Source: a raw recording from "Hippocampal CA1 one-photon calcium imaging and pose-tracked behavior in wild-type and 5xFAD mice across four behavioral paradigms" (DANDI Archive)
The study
Wild-type and 5xFAD (amyloid model of Alzheimer's disease) mice explored open fields or did a contextual fear task, some after saline or the NMDA-receptor blocker MK-801. The collection is for asking how CA1 cells represent place, movement, objects and context across days, genotypes and treatments.

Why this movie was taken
It is one of 201 sessions, not chosen for its content. Mouse F20, a 12-month-old 5xFAD female, moves freely in a round 98 cm arena on day 3 of 3, one day after saline; no injection today. A head-mounted one-photon miniscope images dorsal CA1 through a GRIN lens; GCaMP6s brightens as calcium rises. Left: fluorescence, fixed contrast. Right: local rise above each pixel's 30th percentile, diffuse background removed, black 0 to white +157.8%; field-wide changes show only on the left. The clip runs 0 to 59.43 s, from 284 s into the session, about 0.34 s a frame (10 raw frames averaged), 2 µm a pixel. The source was motion-corrected and lossily compressed (blocky texture). Two-second mean speed is 2-27 cm/s. Rearing was auto-scored at 11.8-13.1, 15.7-17.5, 38.0-38.6 and 42.8-43.8 s; centre visits at 19.2-23.2 and 39.4-41.5 s.

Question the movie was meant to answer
Which CA1 cells change their calcium signal, when and where in the field, and does this relate to position, speed or rearing?

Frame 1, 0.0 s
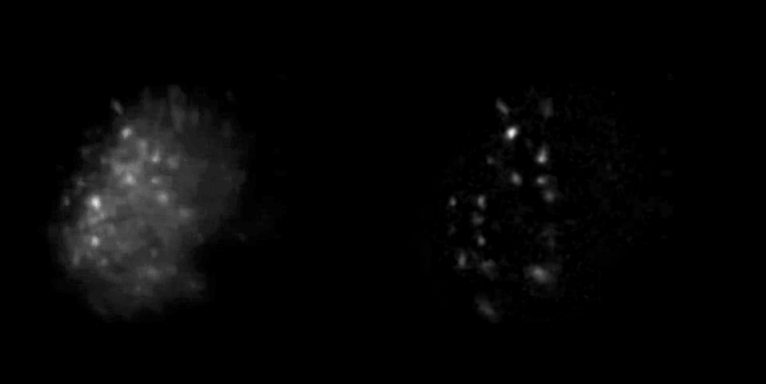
Dorsal CA1 is a thin sheet of densely packed pyramidal neurons, with interneurons in and around it, receiving input from CA3 and entorhinal cortex. When a pyramidal cell fires a burst, calcium enters through voltage-gated channels and NMDA receptors; GCaMP6s binds it and brightens, fading over a second or so, so the signal outlasts the spikes. In other work, many CA1 cells fire only in particular places, and running engages theta rhythm, so a small, changing subset is active as a mouse explores. The recording asks whether F20's cells do this in an arena she has met before, given amyloid pathology that is probably advanced at 12 months; in other amyloid models, place coding is often less precise and some cells are hyperactive.

Right now activity is sparse: about fifteen compact, soma-sized spots stand above their own baselines, led by one cell near the upper edge of the lens field, while the rest of the layer is quiet. Two bright somata on the left flank of the raw view show only modest rises, so much of their brightness is resting fluorescence. Broader, dimmer patches low in the field are probably out-of-focus cells or neuropil. She is neither rearing nor visiting the centre, but one frame cannot link any cell to place.

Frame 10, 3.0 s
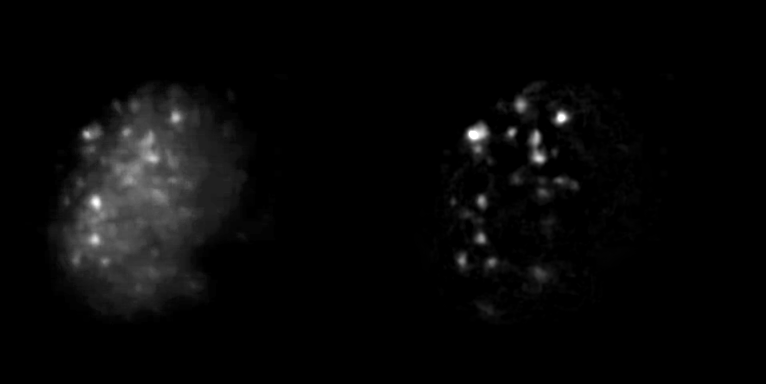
The active set is turning over: new CA1 cells fire in sequence while the earlier leader unloads calcium. Two cells low on the left flank brighten first, by 0.7 and 1.0 s. Between 1.3 and 2.0 s a soma at the upper-left margin jumps to the top of the scale, with a broader glow beside it that may be a second cell or its scattered light; a small soma just below it follows by 2.4 s. A cell near the upper edge climbs from 2.0 s to a peak around 2.7-3.0 s, and at 3.0 s an adjacent pair in the upper middle rises abruptly.

Such fast rises probably mark spike bursts. The first leader instead dims gradually, keeping about two thirds of its rise after three seconds, as GCaMP6s would after firing slows. The two bright flank somata also rise at 3.0 s, so they are active as well as bright at rest. The tissue between the cells brightens by only about a tenth, so these large rises are cellular rather than part of a field-wide wave; neuropil or scattered light could explain the small common rise. Place-cell turnover along her path could produce this order, but one pass cannot show it.

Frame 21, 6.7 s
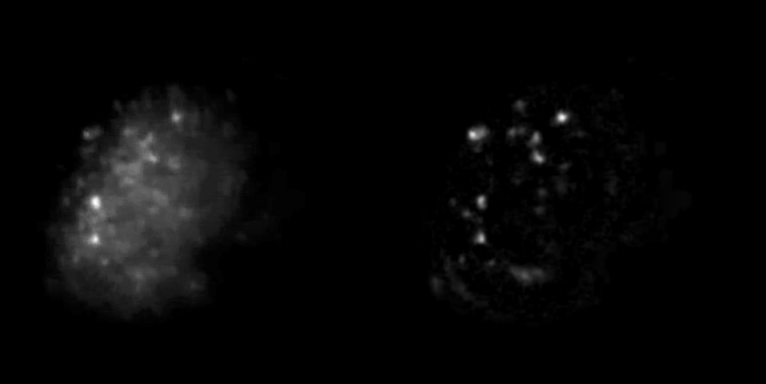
The CA1 population is mostly winding down: the cells that burst around 3 s are clearing calcium, and few new ones join. The last clear recruits come by 3.7 s, when the lower bright flank soma and the lower cell of the upper-middle pair peak and a small soma between the two flank cells appears. Then the upper-left, upper-edge and paired cells fade gradually, while the two low-left cells sink almost to baseline. The upper flank soma barely changes, so it probably keeps firing.

The upper-left cell is still clearly raised almost five seconds after its jump, longer than one brief burst should last with GCaMP6s. Sparse continued spiking or slow clearance of a large load could explain it; amyloid-altered calcium handling is possible but untested here.

Low in the field, a diffuse patch widens into a band and persists, fitting out-of-focus cells or neuropil. A fainter rise at the lower-left margin from 4.7 s may have the same origin, as the field as a whole stays aligned to within about 1 µm. No rearing or centre visit accompanies this.

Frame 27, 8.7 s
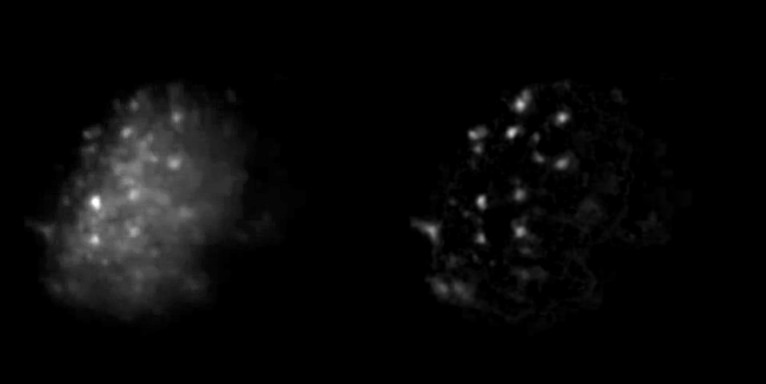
A new group of CA1 cells takes over, including the cell that led at 0 s, as the earlier one keeps clearing calcium. A soma at the top of the field, faintly raised before, jumps by 7.4 s. By 7.7 s the first leader, lying between it and the upper-left cell, fires again to nearly its starting level, and a soma to the right of the lower flank soma joins. A small soma below the upper-left cell follows by 8.1 s, a close neighbour of the top cell by 8.4 s, and two mid-field cells by 8.7 s. Their scattered positions and staggered onsets suggest separate bursts. They follow her arrival at the wall (6.6 s) and a rise in speed from about 8 to 20 cm/s, so a new place or faster running could recruit them.

The whole tissue now brightens in the raw view, something not seen earlier. Its left margin rises from 7.4 s, the right half only from 8.1-8.4 s, and by 8.7 s the tissue between active cells is about a quarter above its 6.7 s level. Neuropil or out-of-focus cells, perhaps driven by a broad input, are likely; blood-flow or focus changes cannot be excluded. A forked signal outside the left lens margin, the lower-left patches and faint tissue outlines belong to this rise, since the field stays aligned to within about 1 µm. The upper-left, upper-edge and paired cells dim further.

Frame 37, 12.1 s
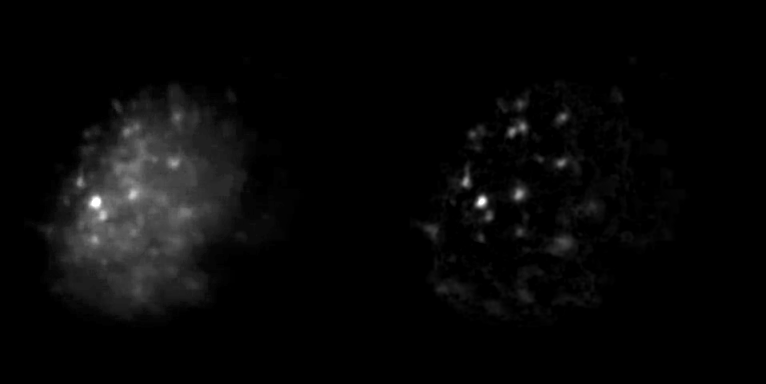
CA1 activity keeps passing from cell to cell, ending with a strong burst in the upper flank soma. By 9.4 s the two new mid-field cells surge, the upper-edge cell brightens again, and another neighbour joins the top cell; the upper-middle pair keeps fading. A left-margin cell with a narrow extension, perhaps a dendrite or a second cell, appears by 10.4 s. By 11.1 s a close neighbour of the cell near the top and a small soma just below the upper flank cell light up.

The tissue-wide brightening peaks at 9.1-9.4 s, about a third above its 6.7 s level, then falls by half in about three seconds. That decay is as slow as the cells' own, so it fits GCaMP6s in many processes or out-of-focus cells, though other causes of brightness change remain possible. She is running along the wall at about 20 cm/s.

The upper flank soma jumps by 11.4 s and stays high at 12.1 s, while most earlier recruits fade. Its jump shows a new burst on top of its raised resting signal. Scored rearing starts at 11.8 s, so rearing itself cannot have triggered the burst; preparatory movement, position or coincidence remain possible.

Diffuse patches on the right (9.4 s) and lower centre (12.1 s) are probably out-of-focus activity. The forked margin signal weakens.

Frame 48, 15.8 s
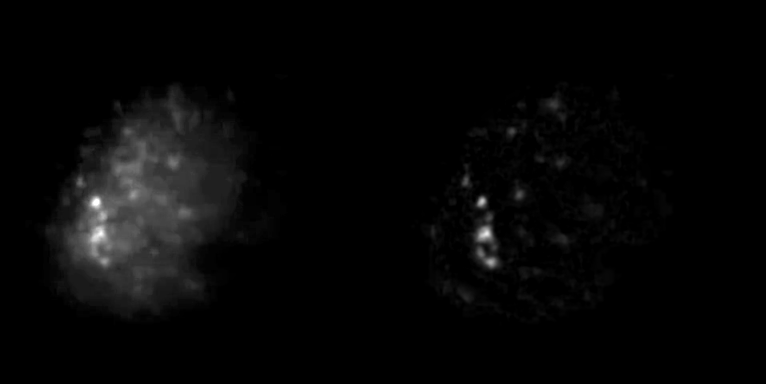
CA1 activity is collapsing to a local group: cells across the field clear calcium while close neighbours on the lower left flank start firing. No clear new cell joins from 12.1 to 13.4 s, covering most of the first rear, and the upper flank soma, mid-field cell and upper cells fade gradually. By 14.1 s a soma below the lower flank cell jumps, with a small neighbour. The lower flank cell begins to rise by 15.1 s, and at 15.8 s that site surges while another soma lights up at the group's lower end. The surge is broader and slightly off the cell's earlier centre, so an adjacent cell probably contributes.

Shared input or local coupling could explain this clustering, as could chance; in other amyloid models hyperactive cells cluster near plaques, but no plaques are visible here. Scattered light blurs the cells together, yet their staggered onsets suggest separate bursts. The surge coincides with the second rear (15.7 s), but the first recruits preceded it, and the first rear brought no such group.

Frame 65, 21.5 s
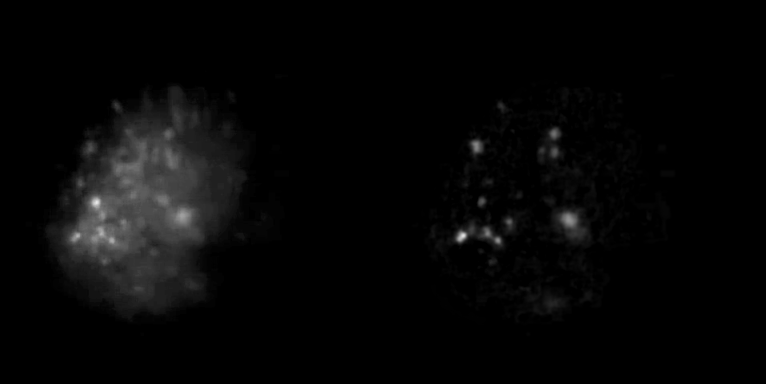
CA1 activity spreads back out from the lower flank group, which clears calcium slowly while scattered cells burst in turn. By 16.8 s, during the rear, an upper-middle soma jumps and a small soma above the upper flank cell appears. By 17.8 s a near neighbour of the upper-middle soma and a cell at the upper-left edge follow. The small soma just below the upper-left cell, which fired weakly near 2.4 and 8.4 s, starts rising by 18.8 s and peaks strongly around 19.5 s; the upper-left cell itself stays quiet.

Two small cells beside the lower flank cell strengthen by 20.5 s. At 21.5 s a low-left margin cell and a broad mid-right source flare, and another upper-middle neighbour joins. The mid-right source is wider than a soma, so it is probably a defocused cell or several cells together.

The upper-left rise began before the centre visit (19.2 s), whereas the last recruits fire during it. Location or speed could drive them, but this single visit cannot tell. The flank group outlasts the rear, partly through slow calcium clearance.

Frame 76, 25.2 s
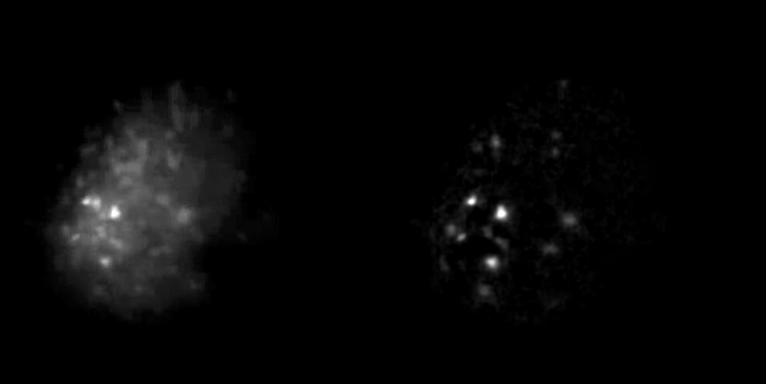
CA1 activity first thins out during the rest of the centre visit, then renews in several cells on the left flank. The low-left margin cell, mid-right source and upper-left cell clear calcium gradually, with only a faint top-edge signal joining at 22.8 s. By 23.5 s a soma to the right of the upper flank cell starts rising, along with a broad, probably defocused source below the mid-right one.

That soma climbs to a strong peak by 25.2 s, when a close left neighbour of the upper flank cell and a soma below the flank group also shine strongly. The upper flank cell itself shows little new rise. Fainter sources at the left margin, below the group and near the upper-left cell also appear, and the tissue between cells begins to brighten, by about a tenth from 24.2 s.

Near-simultaneous onsets could reflect shared input or chance. With no rear scored, this second flank episode weakens the idea that rearing is needed. It follows her leaving the centre (23.2 s), but one exit cannot establish a spatial response.

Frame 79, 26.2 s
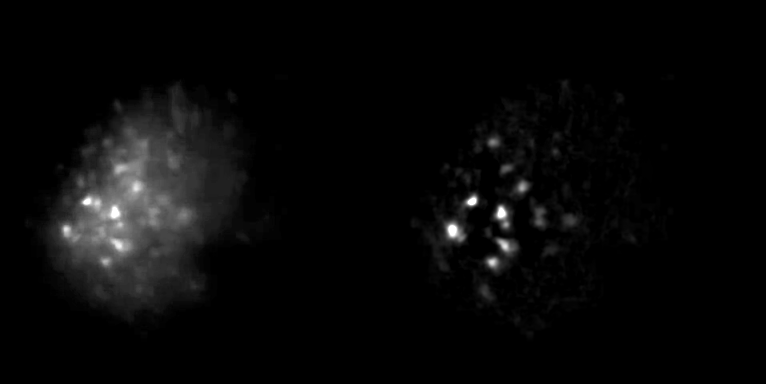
CA1 activity is building on the left flank and spreading toward mid-field, as new cells fire before the last recruits have cleared their calcium. The left-margin cell, only faint at 25.2 s, climbs at each step to one of the strongest signals by 26.2 s, and a soma to the right of the lower flank cell rises alongside it, while the lower flank cell itself stays quiet. This steady climb over a second suggests continued spiking, since a single brief burst would be expected to peak sooner with GCaMP6s.

By 25.9 s a mid-field soma, an upper-middle source and a broader, probably defocused source further right join, followed at 26.2 s by a small soma just below the upper flank cell's right neighbour. About ten sources rise in each of the last two steps, the most so far. The tissue between cells brightens by more than a tenth in the same second, probably through neuropil, out-of-focus cells and scattered light, so a broad input may accompany the selective bursts.

The left neighbour of the upper flank cell stays high, while the soma below the group and the mid-right source dim little. Recruitment continues without scored rearing or a centre visit, and it began before she sped up from about 10 to 25 cm/s near 26 s, so shared input or location are likelier than speed.

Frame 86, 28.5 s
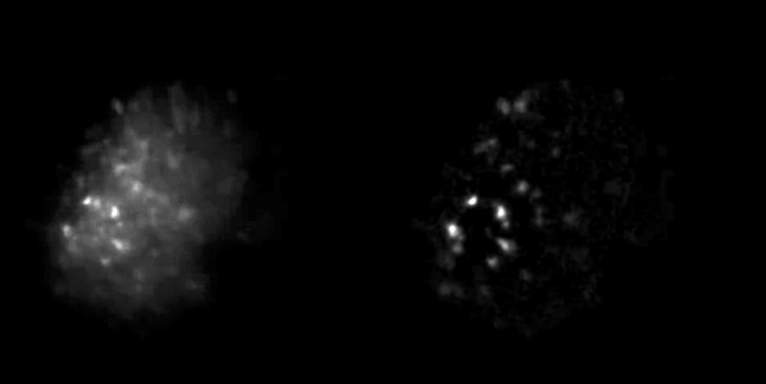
The left-flank CA1 cells now begin clearing calcium, while a smaller, weaker group is recruited at the field's edges. The left-margin cell and the upper flank cell's left and right neighbours have barely dimmed and remain the strongest signals at 28.5 s; the lower flank soma falls more. The right neighbour peaked three seconds ago yet keeps over nine tenths of its rise, so continued spiking is likely. The mid-field soma, which joined late, has lost only about a third. The soma below the group has lost half, so its firing was probably briefer.

At the upper-left edge, one cell appears by 26.5 s and strengthens by 27.5 s; a close neighbour joins by 27.9 s and brightens further. A source just below the left-margin cell becomes distinct by 27.5 s, along with a faint spot low in the field. A diffuse low-left patch from 28.2 s may be neuropil or defocused cells.

The staggered rises suggest separate recruitment rather than a common wave. No rear or centre visit is scored; she runs along the wall at about 25 cm/s, so a changing location could recruit them.

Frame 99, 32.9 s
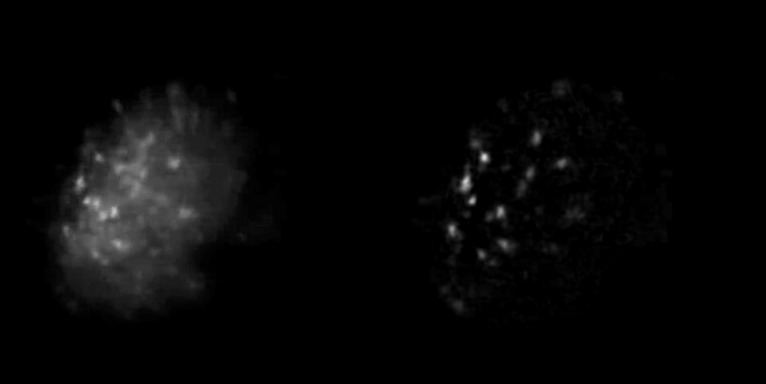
CA1 activity moves up from the left flank: fresh bursts begin in the upper field while the earlier flank cells unload calcium slowly. A soma right of the upper-middle group starts by 29.2 s, peaks near 29.9 s and then fades. By 30.9 s two upper-left margin sources jump almost together; the lower is elongated, perhaps two cells or a soma with its dendrite. Shared input could explain their pairing, as could chance. Two upper-middle somata follow by 32.2 s, after a small soma between the upper flank cell and its right neighbour at 31.6 s. Another, near the lower flank cell, appears at 32.9 s.

The upper-left edge pair falls almost to baseline, yet the upper flank cell's right neighbour is still raised nearly eight seconds after its peak. That favours continued sparse spiking over GCaMP6s decay alone, though slow clearance cannot be excluded. Recruitment again needs neither scored rearing nor a centre visit.

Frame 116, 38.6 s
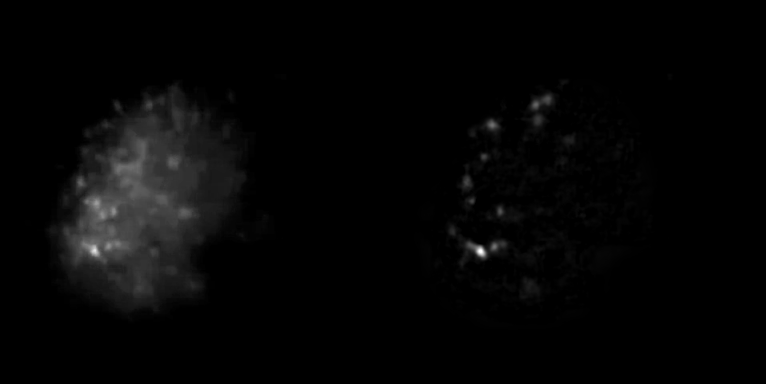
CA1 activity concentrates again in the lower flank group, then recruits cells at the upper edge, while most earlier cells clear calcium. The soma that appeared near the lower flank cell at 32.9 s strengthens by 33.9 s, as the upper-left cell that burst near 2 s fires again, more weakly, by 33.2-33.6 s. Close left and right neighbours join the flank soma by 34.9 s, and it reaches the top of the scale by 35.6 s, staying near it through 36.6 s. Such a sustained rise probably reflects repeated bursts. The haze spreading below it could be scattered light, neuropil or another cell.

The soma right of the upper-middle group brightens slightly again near 33.9 s and fades. By 36.6 s, two adjacent upper-edge sources rise together, and an upper-left soma appears by 38.6 s.

The flank surge precedes the rear (38.0-38.6 s) and is dimming during it, further weakening a link with rearing. Its recurrence in the same neighbourhood fits shared input or excitable cells; returning to a location remains untested. The upper-left margin pair decays over several seconds, suggesting residual spiking or slow clearance.

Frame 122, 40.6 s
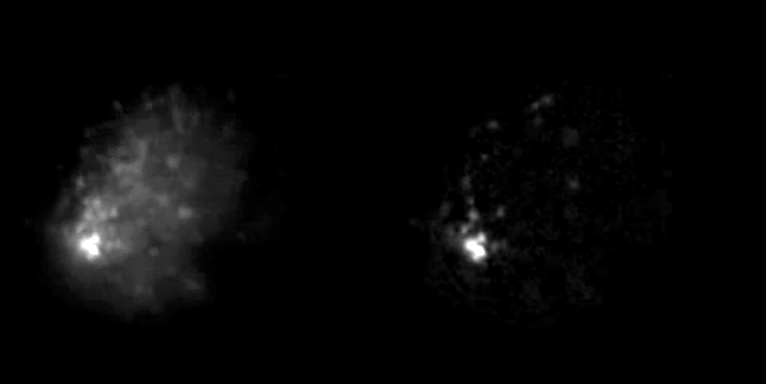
After a second of shared decay, several neighbouring CA1 cells in the lower flank group fire almost together, the strongest local event so far. Until 39.6 s the flank soma and the upper cells only clear calcium. By 40.0 s signal appears just above and to the left of that soma. By 40.3 s it has become several bright lobes, and by 40.6 s the cluster reaches the top of the scale, with another soma joining between it and the upper flank cell. The small pair immediately to its right keeps fading, so recruitment is selective even at this distance.

The lobes suggest several cells bursting within about half a second, probably through shared input or local excitability; plaque-related hyperactivity remains a guess. The raw glow around them may be scattered light or active neuropil. Far tissue also brightens, by about a sixth from 38.6 s, with two faint sources on the right; that common rise begins before the cluster fires, so a broad input or another cause of field-wide change may accompany the local event.

The surge begins after she enters the centre (39.4 s), but the first visit brought no comparable flank surge, so centre location alone is a weak explanation.

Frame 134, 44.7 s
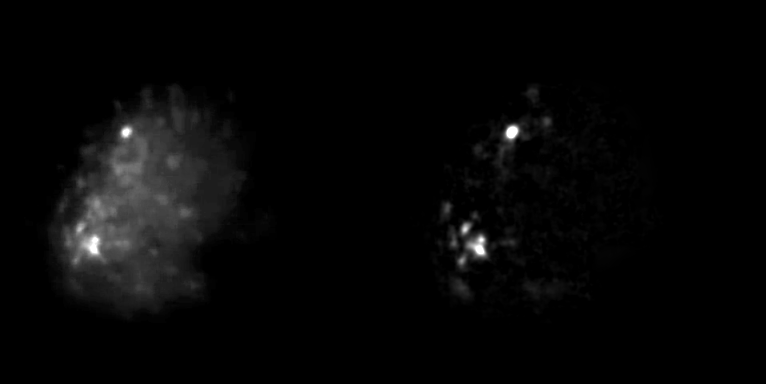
The flank cluster stops recruiting at its core and begins clearing calcium cell by cell, while one CA1 cell far away in the upper-left field fires strongly: the same cell that led at 0 s and fired again near 7.7 s. The cluster core is broadest around 41.3 s, then separates into lobes: its left part fades first, and the upper and lower-right parts stay high at 44.7 s. These unequal decays support several cells, some probably still spiking. Recruitment continues around them: the soma just above and left and a left-margin cell brighten by 41.3 s, elongated sources to the left by 42.6 s, and a soma below and left by 44.0 s.

The upper cell is faint at 42.6 s, jumps by 43.3 s and stays at the top of the scale through 44.7 s, well above its two earlier events, probably through repeated bursts. The faint streak beneath it could be its process or nearby neuropil. Its jump overlaps the rear (42.8-43.8 s), but its first hint precedes it and it outlasts it, and its earlier events came without rears. The cluster outlasts the centre visit, which ended at 41.5 s.

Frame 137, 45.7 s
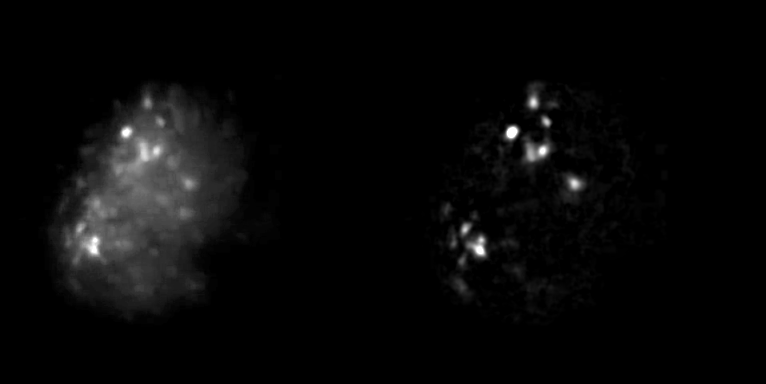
Activity shifts abruptly to the upper field, where about five scattered CA1 sources are recruited within 0.7 s, faster than most earlier turnover. A soma to the right of the bright upper-left cell leads at 45.0 s, with faint hints in the upper-middle and mid-right field. By 45.3 s a top-edge soma, an upper-middle soma with an elongated neighbour, and a broader mid-right source have all risen. Most climb further by 45.7 s while the leader levels off, so its burst was probably shorter.

The tissue between them brightens with them, by about a quarter in the right half of the field and hardly at all around the flank cluster, so a shared input reaching the upper field and strongly exciting selected cells fits better than spread from cell to cell. A sharp-wave ripple is one guess, but she was still moving at about 13 cm/s on average while slowing; synchronous CA1 firing also occurs in running mice, tied to theta rather than ripples (PMC12517686). Leaving the wall (44.7 s) or slowing could equally bring in new cells. The group follows the rear's end by over a second, with no centre visit.

The upper-left cell stays at the top of the scale, probably still bursting, and the flank cluster clears slowly, its lower-left soma fading most.

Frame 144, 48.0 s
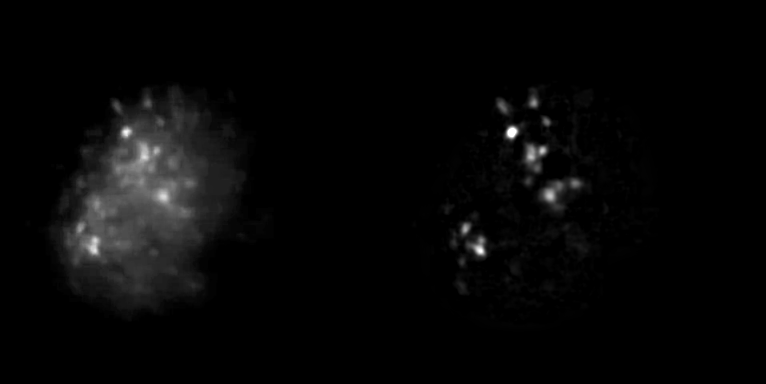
CA1 activity passes to new neighbours of the cells just recruited, after a brief pause in which no clear new cell joins. From 45.7 to 46.3 s the upper-field group mostly clears calcium. By 47.0 s two weaker sources rise below the upper-middle pair, and another appears just left of the mid-right source. An elongated source joins at the upper-left edge by 47.3 s, while a soma beyond the mid-right source's new neighbour is first faint, then climbs to become the strongest recruit by 48.0 s.

This stepwise order looks like local spread, but CA1 pyramidal cells are known to excite one another only sparsely, so sequential input to neighbouring cells is more likely; chance is possible. The slower recruitment, unlike the 45 s event, does not suggest one synchronous volley.

The upper-left cell stays at the top of the scale but dims slightly in the raw view, so its firing is probably slowing. The flank cluster fades gradually. No rear or centre visit is scored; location and speed remain untested.

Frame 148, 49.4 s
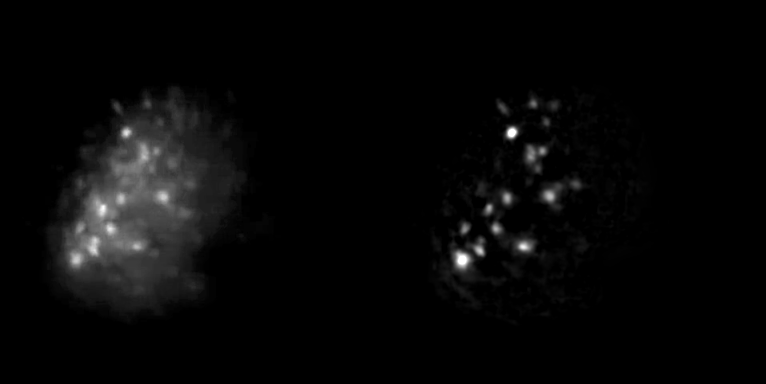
CA1 activity swings back to the left flank and lower mid-field, where one cell leads and several others join almost together. The soma at the lower left of the fading flank cluster, nearly cleared at 48.0 s, starts rising again by 48.3 s and climbs at each step to the top of the scale by 49.4 s. This suggests renewed, sustained bursting; its elongated outline at 48.7 s may include a process or a neighbour. By 49.0 s a mid-field soma, another between it and the cluster, and a broader lower-centre source appear, and by 49.4 s a soma just below and to the right of the upper flank cell joins them.

This late group resembles the 45 s event in speed but involves different cells, so shared input to another subset is likely. She has slowed to about 2 cm/s beside the wall, her lowest speed so far, so input tied to a pause, such as a sharp-wave ripple, is more plausible here than at 45 s, though nothing in the movie reports one. The neighbouring cluster cells keep fading, arguing against general flank excitation. Tissue between cells brightens by about a tenth, which may explain faint outlines at its edges.

The upper-left cell stays high while its neighbours clear calcium. No rear or centre visit is scored.

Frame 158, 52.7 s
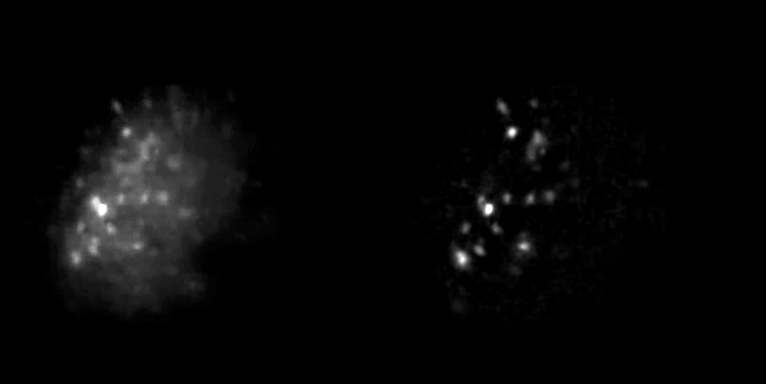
A soma about 20 µm below and to the right of the upper flank soma now dominates CA1 activity, while most of the 49 s group clears calcium. It jumps by 50.0 s and remains very bright through 52.7 s, longer than one brief burst should last, so repeated spiking is likely. The upper flank soma itself brightens by 50.4 s, peaks around 51.0 s and then dims while its neighbour holds. That separate time course argues for two active cells rather than scattered light alone; shared input could recruit both. The upper flank soma looks bright in the raw view but rises only modestly above its baseline, so much of its light is resting fluorescence.

A soma between the two mid-field cells emerges at 50.0 s and is distinct by 50.4 s. Tissue brightness also peaks at 50.0-50.4 s, about a fifth above its 49.0 s level, strongest in the lower and left field around the active cells, and then falls, so neuropil or out-of-focus cells probably shared this input. An elongated upper-middle source follows by 51.7 s, perhaps a cell with its process or two neighbours. The lower-left and upper-left cells decline slowly, probably with some residual firing. Neither rearing nor a centre visit is scored, so neither explains this burst.

